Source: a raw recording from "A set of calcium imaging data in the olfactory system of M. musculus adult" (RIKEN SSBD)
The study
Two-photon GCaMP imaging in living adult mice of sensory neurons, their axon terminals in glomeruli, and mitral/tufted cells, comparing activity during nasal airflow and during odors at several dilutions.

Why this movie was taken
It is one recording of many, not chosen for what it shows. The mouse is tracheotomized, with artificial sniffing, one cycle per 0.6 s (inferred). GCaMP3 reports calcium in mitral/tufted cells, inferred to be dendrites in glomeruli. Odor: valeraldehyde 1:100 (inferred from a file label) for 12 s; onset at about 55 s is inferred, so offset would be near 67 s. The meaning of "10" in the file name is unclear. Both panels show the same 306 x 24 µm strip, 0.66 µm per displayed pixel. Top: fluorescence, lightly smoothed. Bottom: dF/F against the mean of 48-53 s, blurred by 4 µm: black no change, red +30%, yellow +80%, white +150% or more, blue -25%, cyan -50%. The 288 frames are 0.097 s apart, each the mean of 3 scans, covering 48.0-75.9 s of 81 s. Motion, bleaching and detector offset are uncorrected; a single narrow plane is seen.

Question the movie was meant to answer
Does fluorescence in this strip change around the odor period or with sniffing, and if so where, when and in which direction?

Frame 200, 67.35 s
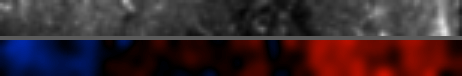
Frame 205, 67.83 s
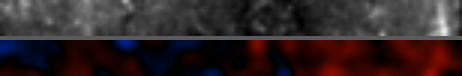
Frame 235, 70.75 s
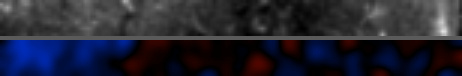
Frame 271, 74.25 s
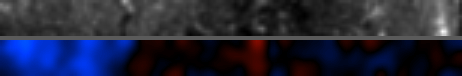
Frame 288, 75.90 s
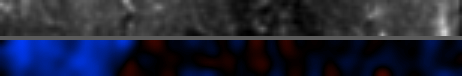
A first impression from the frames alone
A glomerulus-sized calcium deficit starts almost 3 s after odor and comes with a weaker sniff rhythm. Seen: the group's mean is near baseline until about 69.6 s. It then falls to 10% below by 70.75 s and stays about 11-18% below to the end, stopping at the dark profile. The middle group and the tufts beyond the gap stay within a few percent of baseline. The notes measure the sniff swing at 1-2% on first entering the deficit and about a third of its pre-odor size at the end, against about 6% before odor. A 15% dimming alone would leave a swing near 5%, so rhythmic drive itself seems reduced. The start is too late for calcium clearance after odor. The summary says it recurs in three other recordings of this strip. Inference: this glomerulus may have tonic airflow-driven glutamate input that sets its resting calcium, and that input drops after odor through adapted axons, presynaptic inhibition or tuft inhibition. Slow local focus change or a blood-volume change that resets between trials is not excluded.

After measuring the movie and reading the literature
One smell-processing unit goes quiet after odor
In four of four recordings of one strip of mouse olfactory bulb, a patch that normally pulses with every puff of air lost more than half of its pulsing around the end of a 12-second odor, and 2 to 6 seconds later dimmed well below its usual brightness while its neighbours stayed near normal.

What cannot be tested comes first. There is no blank-air trial, airflow trace, calcium-independent label or axon imaging, and all four recordings are of one strip with one odor. The count is four of four recordings of one patch, not of several glomeruli.

Before odor, the leftmost patch, probably one glomerulus of mitral/tufted dendrites, pulses about 10% in amplitude with each 0.6 s artificial sniff. The first reader saw it dim after odor with a weaker rhythm. Both are there. In the main movie the linearised signal holds near rest until 70 s, then lies 23-27% below it to 76 s; allowing for an unknown black level, 14-25%. The neighbours stay within about 5%. The other three movies agree, and each next file starts at a restored level.

The order needs correcting. In four of four movies relative pulsing falls below half first, at 67.3-68.5 s, and the mean falls 1.9-5.5 s later. Meanwhile the mean dips, then overshoots by 7-12% in three movies; in the main movie that overshoot is within noise. The delay shortens from file 7 to 10, and suppression during odor lessens from -15% to +1%. Four files in inferred order make this a lead only.

The best explanation is a temporary loss of ongoing airflow-linked activity in this patch. Dimming alone would leave relative pulsing unchanged, yet it ends at 0.22-0.46 of its former value, whatever black level is assumed. Inside the patch, columns that pulsed more dim more, also after correcting for brightness; outside it there is no such relation, so the earlier whole-strip correlation was mostly patch against rest.

Evidence against deserves equal space. A neighbour's pulsing also dips in all four movies, to 0.51-0.82, during the hold, so weaker airflow is not excluded, though in two movies it recovers while the patch stays silent. The main movie has focus drift, and file 7 perhaps some; files 8 and 9, with stable contrast, show an equally deep deficit. Averaging three scans acts on all epochs alike and cannot produce it. The excerpt ends before any recovery.

Whether input falls or inhibition rises is undecided; published glutamate imaging favours input (PMC8059884). Post-odor suppression of odor-activated glomeruli is already known (PMC13066794), and airflow supports basal glomerular calcium (PMC13116878). What I did not find in print is rhythm loss preceding a delayed fall, and its shortening. The source paper could not be read and may plot it.

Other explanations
1. Airflow weakened or stopped after odor (about 15%, raised). For: no flow trace; C1 swing lower than before odor in 4 of 4 movies during the hold and still 0.60 and 0.75 late in _7 and _10. Against: 1.66 Hz persists in B and C1, C1 recovers to 1.16 and 0.93 in _8 and _9, C1 phase stays within about 30 degrees.
2. Focus drift or tissue movement (about 8% as main cause; a real contributor in _10). For: landmark and contrast loss in _10, smaller in _7. Against: deficit equally deep in _8 and _9 with stable contrast; the dark-zone structure is changed equally at 69-70 and 73-76 s; B and C hold; level restored in each next file.
3. Blood-volume darkening (about 4%). For: seconds-late timing. Against: does not reduce relative swing; rhythm goes first; C, with a far larger odor response (+130% or more in its second 1 s bin in all movies), stays within about 5%. No reference fluorophore.
4. Inhibition inside the bulb: an alternative mechanism within the main explanation, about 30% of it. Sharp edge and delay allow it; untestable here.
5. Ordinary calcium clearance (under 2%): C decays with time constant 0.75-1.05 s, and clearance does not fall below rest seconds later.
6. Bleaching (under 2%): one patch only, resets.
7. Preparation of the movie: 3-scan averaging (0.097 s against a 0.6 s cycle) acts equally on all epochs and cannot create a late loss; gamma and black level change the size, not the sign or the relative swing. The excerpt ends at 75.9 s, so recovery is unseen; the 48-53 s reference sets zero, and earlier baseline cannot be checked.

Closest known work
NEAREST: PMC13066794 (opened in part): mouse mitral/tufted glomerular dendrites, two-photon GCaMP6f; odor-on responders are suppressed after odor and the inverted afterimage persists. Same: post-odor suppression of an on-responding glomerulus. Differs: awake, 5 s odors; in the passages read, no sniff-rhythm loss preceding a delayed drop and no delay that shortens over trials. Left as new: only that order and that shortening, in one patch.
PMC8059884 (opened in part): suppressive mitral/tufted calcium accompanies glutamate suppression; inhalation coupling falls with concentration. Differs: suppression scored only to 0.5 s after offset.
PMC13116878 (opened in part): basal glomerular calcium depends on sensory-neuron spiking and airflow. Differs: nostril plugging and ablation, awake.
PMC3610170 (opened in part): GCaMP2 glomerular dynamics; offset sniff changes can mimic responses in awake mice. No delayed silencing in passages read.
PMC4672005 (opened in part): adaptation during odor; cites a 2013 odor-afterimage paper (PMC3761593, not opened).
PMC7378796 (abstract only): respiration locking of sensory and output neurons.

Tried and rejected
Rejected as sole causes: repeated frames and saturation, lateral drift, loss of bright puncta only, uniform dimming or black level with unchanged rhythm, a sine-fit artefact (cycle peak-to-trough agrees).
Went against my reading: whole-strip sniff-to-deficit correlation does not hold outside A; C1's swing dips in 4 of 4 during the hold; _10's hump is within noise and _10 drifts in focus; order trend rests on 4 files, chance about 1 in 24 for one stated direction, and was noticed afterwards.
Could not be run: blank air, other odor or field, flow trace, reference fluorophore, recovery after 75.9 s.
Searches for delayed post-odor loss of sniff locking found no paper reporting it; this is a limited title and abstract search.

